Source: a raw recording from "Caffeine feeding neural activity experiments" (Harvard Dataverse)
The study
Five starved, tethered adult female Drosophila were imaged in 4-min trials before, during and after drinking sucrose alone (one fly) or sucrose with 8 mg/ml (one) or 40 mg/ml caffeine (three). Pre-feeding trials and the sucrose-only fly are controls; trials of one fly are repeated measures.

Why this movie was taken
It is an unfed baseline of high-caffeine fly 1, starved 21-23 h, on an air-supported ball, starting 9 min before its feeding trial. No stimulus is listed. Top left: two-photon cross-section of the cervical connective (axons between brain and nerve cord), dorsal up (inferred), paired giant fibres at the dorsal midline; green pan-neuronal GCaMP6f (calcium), magenta tdTomato (anatomy); not motion-corrected; 0.48 µm/px across. Top right: motion-corrected GCaMP dF/F, black 0 or less, blue 40%, red 100%, orange 200%, yellow 300%, white 400% or more; F0 from this trial's dim frames; residual motion can mimic signal, mainly at edges. Bottom: synchronised side camera, head right, no scale, averaged over the same bins, so steps are not resolved. 243 frames, 0.986 s each (16 scans averaged), covering 0-239.5 s.

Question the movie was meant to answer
What do connective calcium signals and behaviour look like in this starved fly before feeding, and do they vary together?

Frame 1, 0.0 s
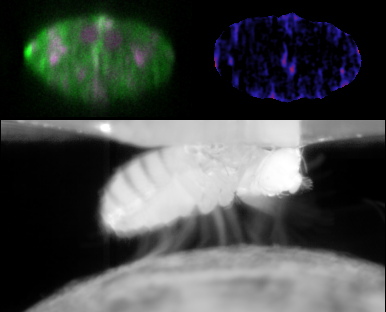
The cervical connective is the fly's neck cable: descending axons carry commands from the brain to leg and wing circuits in the nerve cord, and ascending axons report movement and body state back. Spikes open voltage-gated calcium channels, and the calcium that enters brightens GCaMP6f over a few tenths of a second and fades more slowly, so each one-second bin pools many spikes from many axons. TdTomato does not respond to calcium and marks anatomy. The paired large round profiles beside the dorsal midline, richer in tdTomato than in GCaMP, are the giant fibres, whose known role is rapid escape.

This starved fly has had no food or caffeine, so the trial asks how axonal calcium and spontaneous behaviour covary at baseline. In other work, starvation raises locomotion, and most recorded ascending neurons encode walking or resting (PMC10076225).

The fly starts out active: its legs are smeared into several faint positions beneath a sharp, tethered body, and the ball's texture is streaked, probably because it is walking. Connective calcium is thinly and widely raised, mostly 0–40% above F0, with small patches of about 50–70% at the midline and rim; those at the rim may be residual motion. One bin cannot say whether this weak, scattered elevation belongs to the walking.

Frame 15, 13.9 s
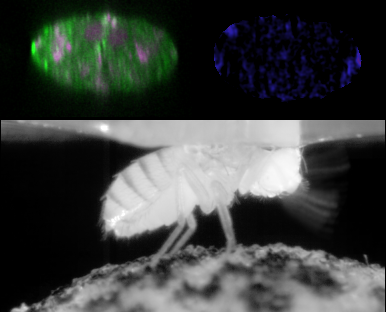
The starved fly walks in short bursts and keeps halting, until it stands with only its forelegs moving. Through about 5 s all the legs blur; at 5.9 s the middle and hind legs plant, at 7.9 s the fly steps again, it stands at 8.9–9.9 s, and at 10.9 s every leg blurs over a smeared ball. By 13.9 s the forelegs are off the ball and sweep a fan in front of the head, perhaps reaching or rubbing, since strokes over the eye are not resolved.

One dorsolateral axon or bundle follows these bursts slowly. Its GCaMP passes 200% by 2 s and is still there at 5.9 s over planted legs, sinks to about 80% by 9.9 s, rises to about 140% one second after the last burst, and falls to about 45% at 13.9 s. It therefore outlasts walking by a few seconds, but each new burst renews it. The opposite lateral rim also rises, to nearly 150% at 5.9 s.

A dorsal midline cluster, just above and between the giant fibres, rises to about 130% at 10.9 s with the last burst. Small central patches fade once the legs are planted, fitting less locomotor drive and leg feedback, or less tissue motion. The giant fibres show no clear rise.

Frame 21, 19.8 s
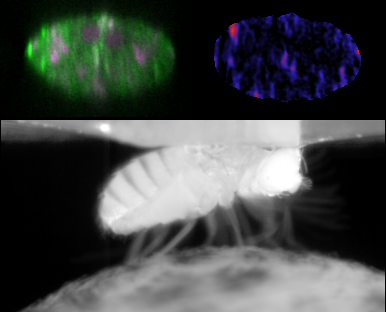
The fly runs two motor programs in turn, each with a different set of active axons. From 14.8 to 16.8 s the other legs stand on a still ball while the forelegs are held together ahead of the head, blurred mainly at their tips, probably rubbing, a grooming action. About a second into this, the two outer halves of the dorsal midline cluster jump to roughly 200–250%, as bright twin profiles in raw GCaMP with a darker gap between them. Their symmetry, and a steady connective, favour real calcium. The pair could carry foreleg grooming command or feedback, but it was also active in the walking burst at 10.9 s, so an unseen action is possible.

By 17.8 s all the legs and the ball blur as walking resumes, some foreleg strokes still reaching forward. The paired bundle fades over the next two seconds to about 40%, which may include slow GCaMP decay. The dorsolateral axon returns, reaching about 100% by 19.8 s, alongside small midline patches and a weak diffuse rise. It was near its floor during the still-ball rubbing, so its return strengthens its link to walking, with a lag of one to two seconds.

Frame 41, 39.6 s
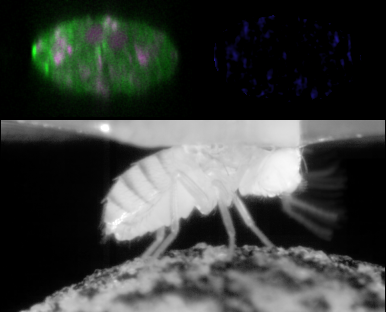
The starved fly alternates walking bouts with short pauses, and connective calcium follows walking, weakly, more than it follows foreleg movement. From 20.8 s it stands on a still ball, and at 22.8 s the axons are near their floor. At 26.7 s the legs and ball blur, and sparse patches up to about 40% return across the connective, though tissue motion may add to them; a more vigorous bout at 33.6 s does little more. At 29.7 and 39.6 s the forelegs sweep ahead of the head over planted legs, and calcium is low again. Near-floor dF/F means close to resting calcium, not silence.

The dorsal midline bundle stays dark during these sweeps, so it does not report foreleg motion in general; its earlier burst may belong to rubbing or an unseen action. The dorsolateral axon reaches only about 40% at 26.7 and 33.6 s, weakening its link to walking onset. A spot on the opposite dorsolateral side reaches about 70% at 27.7 s and 80–100% at 36.6–37.6 s, each time as the ball turns slowly under sweeping forelegs. Its return in matching circumstances suggests a signal such as turning or posture, though residual edge motion could recur the same way.

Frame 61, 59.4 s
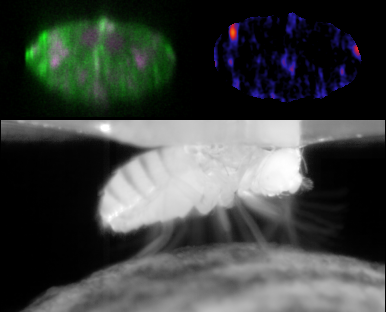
The starved fly extends its proboscis twice while standing, with walking between and after, and its active axons follow different schedules. At 42.6–43.5 s, over a still ball, the blunt proboscis hangs beneath the head while a foreleg is held or swept ahead, and the paired dorsal midline bundle reaches about 175% for one bin. Extensions at 52.5–55.4 s, over planted legs, leave the pair at its floor. Neither the proboscis nor the foreleg stance alone explains the bundle. In other work flies often extend the proboscis spontaneously at rest, and some ascending neurons count such extensions over many seconds (PMC10076225).

The dorsolateral axon lags walking. It reaches about 180% at 46.5 s as the legs and ball move, holds near 170% over planted hind legs at 49.5 and 52.5 s, and sinks to its floor by 55.4 s of standing. When walking resumes at 56.4 s it is still low, then jumps to about 150% one second later. It therefore behaves like a slower locomotor or arousal state rather than a step signal.

By 59.4 s vigorous leg movement brings diffuse weak elevation, central patches near 60% and an opposite lateral-rim signal near 100%. Ascending feedback may contribute, but the connective is visibly displaced. The giant fibres stay dark.

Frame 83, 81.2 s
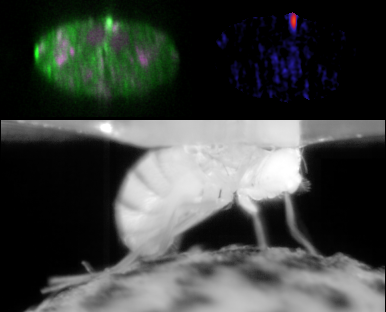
The starved fly walks in short bouts, then within a second or so bends its abdomen steeply down; by 79.2 s it is fully curled, and at 81.2 s the hind legs reach back past it, probably posterior grooming such as hind-leg rubbing, though pushing on the ball could look similar. Flexing the abdomen needs its own motor drive and should excite abdominal and leg sensory neurons.

The dorsolateral axon stays near 90–150% through alternate halts and bouts to 67.3 s, then drops to about 25% at 68.3 s and lower after, although the legs blur in that same second. It is near its floor at 74.2 s, when the proboscis is out and the forelegs sweep, and returns to 75–85% at 76.2–77.2 s with another short bout. Walking often brings it back but cannot hold it on. The opposite rim signal fades with it.

By 81.2 s a single midline axon or tight bundle, in the gap between the halves of the earlier dorsal pair, reaches about 130%, as one bright profile in raw GCaMP, while the forward legs are planted. The paired halves stay low. This is a second midline source, perhaps tied to posterior grooming or abdominal posture. The giant fibres stay dark.

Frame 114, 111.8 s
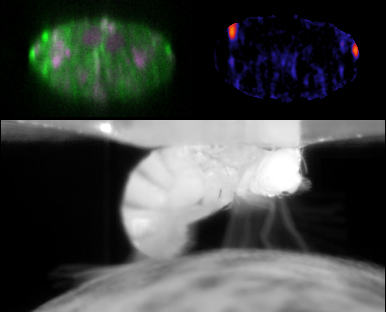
The fly keeps its abdomen bent down while its legs work vigorously, and separate axon groups switch on and off within this one posture. Blurred legs over a smeared ball fit stepping or pushing, mixed with foreleg reaching; faint arcs behind the abdomen, clear at 93.0, 99.0, 101.9 and 105.9–106.9 s, are probably hind-leg strokes.

The single midline axon is still above 100% at 86.1 s, near its floor at 91.0 s, about 270% at 93.0 s, dark at 97.0 s, about 210% at 99.0 s, near 140% at 102.9 and 106.9 s, and dark at 111.8 s. The paired bundle on either side stays silent. The two tallest bursts fall in bins with strong hind-leg strokes, so it may carry commands for, or feedback from, strokes over the abdomen; a tonic abdominal-posture signal is unlikely.

The dorsolateral axon and the opposite lateral rim rise together around 90, 107 and 111.8 s, and both are low at 97.0 s despite leg movement, so they may share a motor state. They can be high while the midline axon is dark, as at 111.8 s. There both also brighten in raw GCaMP without matching tdTomato, so residual motion alone seems an unlikely explanation. The giant fibres stay dark, giving no sign of escape drive.

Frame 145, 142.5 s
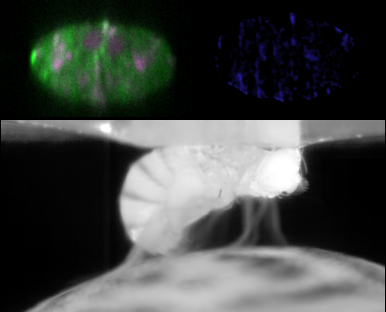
The starved fly keeps its abdomen bent, and the single midline axon fires in bursts with hind-leg strokes while the lateral axon pair fades and only partly returns. The midline axon is above 200% at 113.8–115.8 s, about 210% at 127.7 s, 220–250% at 131.6–132.6 s and near 230% at 136.6 s, falling to about 35% by 142.5 s. The tallest burst comes at 115.8 s, when the forelegs stand on a still ball and the hind legs work over the abdomen, which separates it from walking and fits abdominal grooming. Strokes behind the abdomen accompany most bursts; faint strokes at 126.7 s come one bin before one. Command and feedback cannot be told apart.

The paired midline bundle, silent through most of the bend, appears on its own at 119.8 s near 110%, and beside the single axon at 136.6–137.6 s near 140%, without an obvious separate movement.

The dorsolateral axon falls from near 200% to its floor by 119.8 s, flashes back to about 115% at 124.7 s during vigorous stepping, and then stays mostly below 70%. Neither leg movement nor abdominal posture is enough to hold it on. The giant fibres stay dark.

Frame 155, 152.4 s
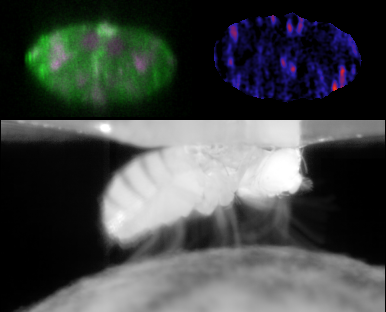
The starved fly ends its abdominal bending in steps and goes back to vigorous leg movement, probably walking, as the connective moves from isolated bursts to sparse, widespread activity. At 143.5–144.5 s, with long faint strokes behind the abdomen and ahead of the head, the single midline axon rises to roughly 170–190%, with matching bright raw GCaMP, while the paired bundle beside it stays dark. One second later the middle and hind legs are planted, the ball is still and the axon is below 50%, although the abdomen stays bent and the forelegs still sweep. This strengthens the link to hind-leg strokes over posture or foreleg motion.

The abdomen lifts by 147.5 s, through another pause at 149.4 s, and is straightest at 152.4 s as the legs blur. Diffuse weak dF/F then joins midline, dorsolateral and central patches of about 60–80%. Ascending leg feedback could contribute, but both tdTomato and GCaMP are smeared, so residual motion probably inflates the patches, especially the brighter lower-rim spot. The giant fibres stay dark.

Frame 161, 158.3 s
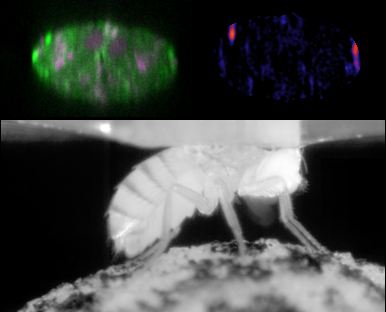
The starved fly walks, then stops and extends its proboscis, and its connective separates axons that follow walking from a lateral pair that outlasts it. Through 155.4 s the legs and ball blur while weak diffuse dF/F and scattered central and ventral patches persist; they thin at 156.4 s as the ball slows and are nearly gone by 157.4 s, when the legs are planted. That fits falling locomotor command and leg feedback, along with reduced tissue motion.

The dorsolateral axon and opposite lateral rim rise together to about 210% by 154.4 s. The rim peaks near 270% at 156.4 s, both are still near 200% at 157.4 s over a still ball, and they have fallen to about 140% and 115% at 158.3 s, with matching bright raw GCaMP. Residual motion is thus an unlikely source, and the fade is slow enough to suggest some continued spiking, perhaps tied to posture as the abdomen droops again.

The proboscis hangs extended beneath the head at 157.4 and 158.3 s, as it did in earlier pauses. Neither midline source responds, although the single axon had shown a brief rise near 90% at 156.4 s. As at 52–55 s, extension without food does not by itself drive the midline bundle.

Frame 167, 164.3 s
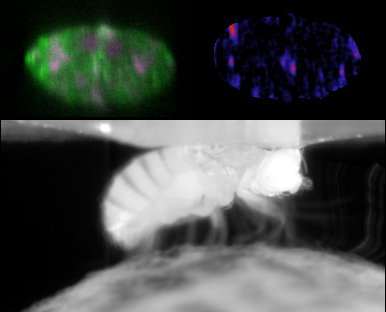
The starved fly rests for about four seconds, then abruptly starts moving again, probably walking, and the lateral axon pair switches off before returning about a second after the legs start. The pair falls from about 115–140% at 158.3 s to about 40–60% a second later and to near its floor by 160.3 s, while the abdomen stays bent over planted legs. It more than halves each second, close to what indicator decay alone could give, so spiking had probably ceased by then, and an unchanged posture argues against my suggestion that the pair tracks abdominal curling.

At 162.3 s the abdomen tip blurs and the proboscis reappears beneath the head without a calcium rise. By 163.3 s all the legs and the ball blur, with weak diffuse dF/F and only traces in the lateral pair; at 164.3 s the dorsolateral axon nears 100%, central patches about 80% and the opposite rim about 65%. Leg feedback or a motor state could recruit these axons with that delay, but the connective is displaced and smeared, so residual motion probably contributes. The midline sources and giant fibres show no clear rise.

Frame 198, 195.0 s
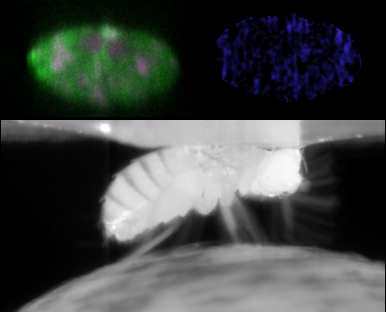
The starved fly alternates stepping with standing, and its two midline sources take turns. The paired bundle belongs mainly to stands and halts. It reaches about 100% at 169.2 s over planted legs, about 170% at 176.2 s as the fly halts, and then, after two still seconds in which the proboscis is extended, jumps to about 400% at 189.0 s, still near 270% at 190.0 s, with a steady ball and the proboscis retracted. The fly had already stood for two seconds, so decay of a walking burst cannot explain it; a pause-related or hidden mouthpart action could. In other work some descending axons beside the giant fibres encode resting (PMC9605690). The proboscis is out again at 191.0 s as the pair fades. The single midline axon instead rises with leg movement, to about 130% at 173.2 s and 185% at 193.0 s.

The dorsolateral axon spans standing and stepping: about 165% over planted legs at 168.2 s, 190% with the opposite rim near 125% at 180.1 s, and about 100% at 185.1 s. Both halves of this lateral pair are low at 195.0 s despite leg movement and foreleg sweeps. Only weak, diffuse dF/F then remains. The giant fibres stay dark throughout.

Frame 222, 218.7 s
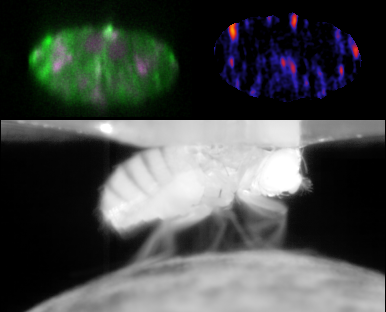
The starved fly steps, stands for several seconds with its proboscis out, then walks vigorously, and connective activity is sparsest during the stand and broadest during the walk. The paired midline bundle peaks near 215% at 201.9 s, over planted middle and hind legs, and has fallen to about 120% by 202.9 s as the legs blur. From 205.9 to 212.8 s the fly stands; the forelegs sweep and are then held out together, and the proboscis extends far below the head at 209.8 and 211.8 s. The pair stays near its floor throughout, so standing, held forelegs and proboscis extension are each insufficient to drive it. A ventrolateral rim spot, which has built up since about 188 s, stays near 100% through the stand and dips when the legs move, so leg movement does not cause it, though a registration offset could.

Legs and ball blur again by 213.8 s, and the single midline axon rises to about 80% a second later. At 218.7 s, with the abdomen raised, it reaches nearly 120%, the dorsolateral axon about 200% and the opposite rim about 120%, alongside central patches. This probably combines locomotor state and leg feedback, with some residual motion. The giant fibres stay dark.

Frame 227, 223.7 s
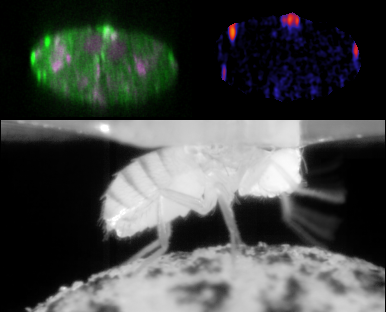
The starved fly stops walking and begins sweeping its forelegs, and the connective swaps broad walking-related activity for a few discrete axon bundles. Through 221.7 s the legs and ball blur with weak, diffuse dF/F, fluctuating central patches and a single midline axon at about 65–130%. At 222.7 s the middle and hind legs are planted on a still ball, but the diffuse signal has barely eased; by 223.7 s it and the central patches have largely gone. That one-second lag fits indicator decay after lost locomotor drive and leg feedback.

At the stop the paired midline bundle rises from its floor to about 130–160%, with brighter raw GCaMP, and the single axon peaks near 145%; all hold above 90% at 223.7 s. The pair was silent during the walk, so decay of a walking burst cannot explain it. It may mark the switch to a particular foreleg action: one foreleg is raised across the eye, though head contact is unresolved and earlier sweeps left the pair dark.

The dorsolateral axon, about 180% at 223.7 s, and opposite rim, near 100%, outlast walking by at least a second, as before, perhaps carrying a slower motor state. The giant fibres stay dark.

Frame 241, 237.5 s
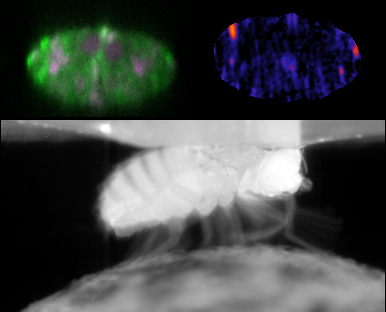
The starved fly comes to full rest and then walks again, and its lateral axon pair goes quiet and returns about a second after the legs. By 225.6 s the legs are mostly planted, both midline sources are dark and the lateral pair is fading; by 227.6 s the pair is near its floor. The proboscis is extended beneath the head at 227.6 and 228.6 s without any midline response, again arguing against a simple mouthpart signal.

At 229.6 s the legs and ball blur while the pair is still below 40%; at 230.6 s the dorsolateral axon is back near 150%, with weak diffuse dF/F and central patches, and it reaches about 200% by 234.6 s. The opposite rim follows at a lower level, near 80% at 230.6 s and about 175% by 234.6–235.5 s, so the pair shares a state but not identical timing. Locomotor drive and leg feedback probably contribute, although displaced tissue may inflate the patches.

The ventrolateral rim spot persists through rest and fades or shifts with walking, which favours a position offset over motor activity. The giant fibres stay dark. At this unfed baseline, walking and calcium covary loosely, axon group by axon group.

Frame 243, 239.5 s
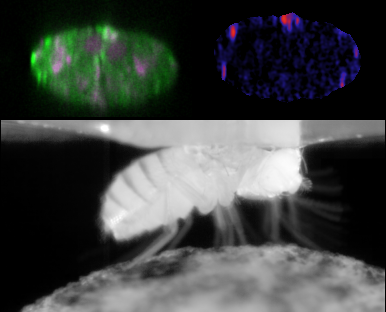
The starved fly stops walking and turns to foreleg sweeping, and the paired dorsal midline bundle fires as it stops, much as it did at 222.7 s. At 238.5 s the hind and middle legs are planted on a nearly still ball, the forelegs sweep ahead of the head, and the pair jumps from about 40% to roughly 170–230%, its halves separate and bright in raw GCaMP; the single axon between them rises less. This repeat favours a signal for some walk-to-foreleg-action switches, but other stops and sweeps left the pair dark.

Central patches vanish and diffuse dF/F halves in the same second, while the lateral pair stays above 130% and fades to about 110% and 60% only at 239.5 s, again outlasting walking. By then the middle legs occupy several blurred positions and the ball softens slightly, probably small steps, yet no diffuse signal returns; that signal seems to need vigorous walking, or its tissue motion.

The giant fibres stay dark to the end. Before feeding, then, calcium and behaviour covary, but by axon group and inconsistently, in one trial of one fly.

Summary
The cervical connective carries descending motor commands and ascending body-state signals; GCaMP6f reports spike-linked calcium pooled over one-second bins. This starved, unfed fly alternated walking, standing, foreleg sweeps, proboscis extensions and, from about 79 to 146 s, abdominal bending with probable hind-leg grooming. Most axons stayed near baseline calcium, and four patterns stood out. Vigorous walking often brought weak, diffuse dF/F and central patches, which faded within about a second of stopping; leg feedback probably contributes, but so does tissue motion. A dorsolateral axon and the opposite rim rose together (r about 0.8), roughly a second after walking began, and could outlast it (157, 224 s). A paired dorsal midline bundle flashed mostly at halts and stands (16, 43, 169, 176, 189, 202, 223, 238.5 s). A separate single midline axon between its halves fired instead with hind-leg strokes during abdominal bending (93, 99, 113–116, 128, 131–137, 144 s) and more weakly with walking. The giant fibres showed no clear rise, giving no sign of escape drive.

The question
Partly answered. Before feeding, calcium was sparse and intermittent while behaviour kept changing, and the two covaried by axon group. The single midline axon gives the closest match: over the bend its calcium followed strokes behind the abdomen (r about 0.67), with the paired bundle almost silent. At stops, diffuse and central signals fell at 157.4, 223.7 and 238.5 s while the lateral pair persisted, and the paired bundle rose at 222.7 and 238.5 s. Counterexamples limit this: walking at 33.6 s came with little calcium, the lateral pair was low during leg movement at 195.0 s, and most halts, foreleg sweeps and proboscis extensions left the paired bundle dark. Residual motion rises with walking, steps are unresolved, and this is one trial of one fly, so neither causality nor a typical baseline can be established.

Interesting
1. A single midline axon fires with hind-leg strokes over the bent abdomen, most strongly at 115.8 s with the forelegs planted. GCaMP brightens there without tdTomato, and in a later trial of the same fly, after caffeine, the strongest bursts at this site again come with a bent abdomen. Fairly confident that it is real calcium and tied to posterior grooming; unsure whether command or feedback. Test: image candidate lines with high-speed hind-leg tracking, then activate and silence them.

2. The paired midline bundle flashes at some halts and during some stands, including about 400% at 189 s, after two still seconds with the proboscis extended. It may signal halting, rest or a hidden action; resting-related descending axons lie near the giant fibres in other flies (PMC9605690). Fairly confident in the bursts, not in their role. Test: fast multi-camera imaging across many transitions, then optogenetic activation and silencing.

3. The lateral pair lags walking onset by about a second and outlasts stops by one to several seconds, as a slow motor or arousal state might. Moderately confident that it is real calcium, less of its meaning. Test: cell-type-specific imaging, motion-corrected against tdTomato, modelled with indicator decay.

4. The proboscis extends without food in many pauses (43, 53–55, 74, 157, 188, 210–213, 228 s), usually without a midline rise. Flies do this spontaneously at rest (PMC10076225), so hunger need not be the cause. Test: close-up mouthpart video in starved and fed flies.

